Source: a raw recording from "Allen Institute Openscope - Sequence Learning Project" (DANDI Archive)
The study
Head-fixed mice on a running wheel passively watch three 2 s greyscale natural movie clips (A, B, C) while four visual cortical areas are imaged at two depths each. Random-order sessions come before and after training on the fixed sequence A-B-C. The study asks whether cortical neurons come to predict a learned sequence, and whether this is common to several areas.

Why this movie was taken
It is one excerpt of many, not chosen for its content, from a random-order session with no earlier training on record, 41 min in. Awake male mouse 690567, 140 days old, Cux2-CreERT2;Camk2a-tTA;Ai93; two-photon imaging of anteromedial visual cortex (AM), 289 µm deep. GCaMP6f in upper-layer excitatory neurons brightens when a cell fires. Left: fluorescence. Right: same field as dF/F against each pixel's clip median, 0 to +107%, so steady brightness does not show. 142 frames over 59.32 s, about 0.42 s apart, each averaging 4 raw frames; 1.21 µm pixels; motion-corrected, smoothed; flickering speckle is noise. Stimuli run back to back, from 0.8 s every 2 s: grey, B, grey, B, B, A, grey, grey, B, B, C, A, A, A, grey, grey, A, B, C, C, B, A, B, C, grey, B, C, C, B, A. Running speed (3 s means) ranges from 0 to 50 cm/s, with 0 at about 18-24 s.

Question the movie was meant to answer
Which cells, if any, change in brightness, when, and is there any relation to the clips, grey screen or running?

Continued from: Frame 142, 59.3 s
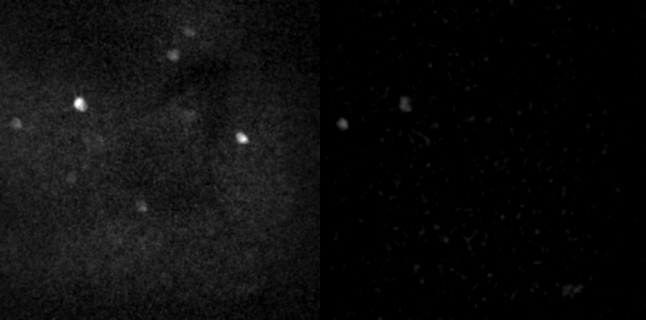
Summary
Upper-layer excitatory neurons in AM fired sparsely and briefly, one small group handing over to another. Spikes admitted calcium, GCaMP6f brightened, and most cells faded within one to two seconds. At 0.0 s one right-hand neuron was up, in grey; at 10.1-10.5 s, two low-field neighbours. Firing occurred in grey (5.5, 13.5 s), during clips and while the mouse stood still (18.1-20.6 s). The population was then nearly silent until two cells lit at 24.8 s, about when running resumed.

The largest event began at 29.4-29.9 s, in grey, when the bright right-hand neuron surged and its dendrites lit, probably through backpropagating spikes. The branches relit at 31.6-32.0 s and 36.2-37.0 s. They then mostly cleared within about 1.5 s, while the soma was still bright at 42.5 s and reached its median only at about 48.4 s. The bright left-hand neuron made a smaller event with dendrites at 58.1-58.5 s. The background rose and fell almost identically at each repeat of a clip, evenly across dim and bright tissue, so it is most likely screen light.

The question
Most cells that change do so once or twice, without relation to a clip, but four follow the stimulus. A corner neuron rose in all six Cs (22.7, 38.7, 40.0, 47.5, 54.7, 56.4 s) and nowhere else. The left-hand cell of the low-field pair rose 1.3-1.8 s into B: clearly in six of ten Bs (4.2, 8.4, 10.1, 20.6, 36.2, 46.3 s), weakly in three, and at no other time. A far-left neuron fired as B ended in five of ten (4.6-5.0, 10.9, 36.6, 46.7-47.1, 58.9 s). The upper neuron rose after all four clip-to-grey changes (5.5, 13.5, 29.4, 49.6 s), with one small rise in C (54.3 s). An apparent early-B response (3.4, 7.2 s) failed later.

Running is not required: the corner and low-field cells answered their clips while the wheel was still or nearly so (18-24 and 54-57 s). Two cells at 24.8 s may follow the restart, but 3 s speed means cannot show it. The right-hand neuron's surge matches no stimulus. Sequence learning cannot be judged from one session.

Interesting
1. Each clip-following cell fires at its own moment, early evidence of a code for time within a clip. Confidence is fairly high for the corner and low-field cells: shuffling the stimulus order 3,000 times never matched either, among 32 sites examined. The far-left neuron fails half its trials, but in a training-session minute of the same field four days later it again fired only as B ended, in five of ten Bs. Count all repeats in the session, before and after training.

2. The upper neuron may signal clip offset, perhaps by rebound from suppression, since it showed no clear new rise at grey-to-grey boundaries (14.8, 30.8 s), although it was still up at both. Confidence is moderate. Align all the session's offsets with running speed and vary clip length; firing should follow the offset.

3. The bright right-hand neuron's soma declined smoothly for roughly eleven seconds after its dendrites last lit. Strong GCaMP6f expression may buffer a heavy calcium load, or tapering spikes may continue. I am confident of the time course, not the cause; its dark nucleus at 29.9 s argues against the nuclear filling associated with GCaMP toxicity [PMC9699699]. Cell-attached recording during imaging would separate these.

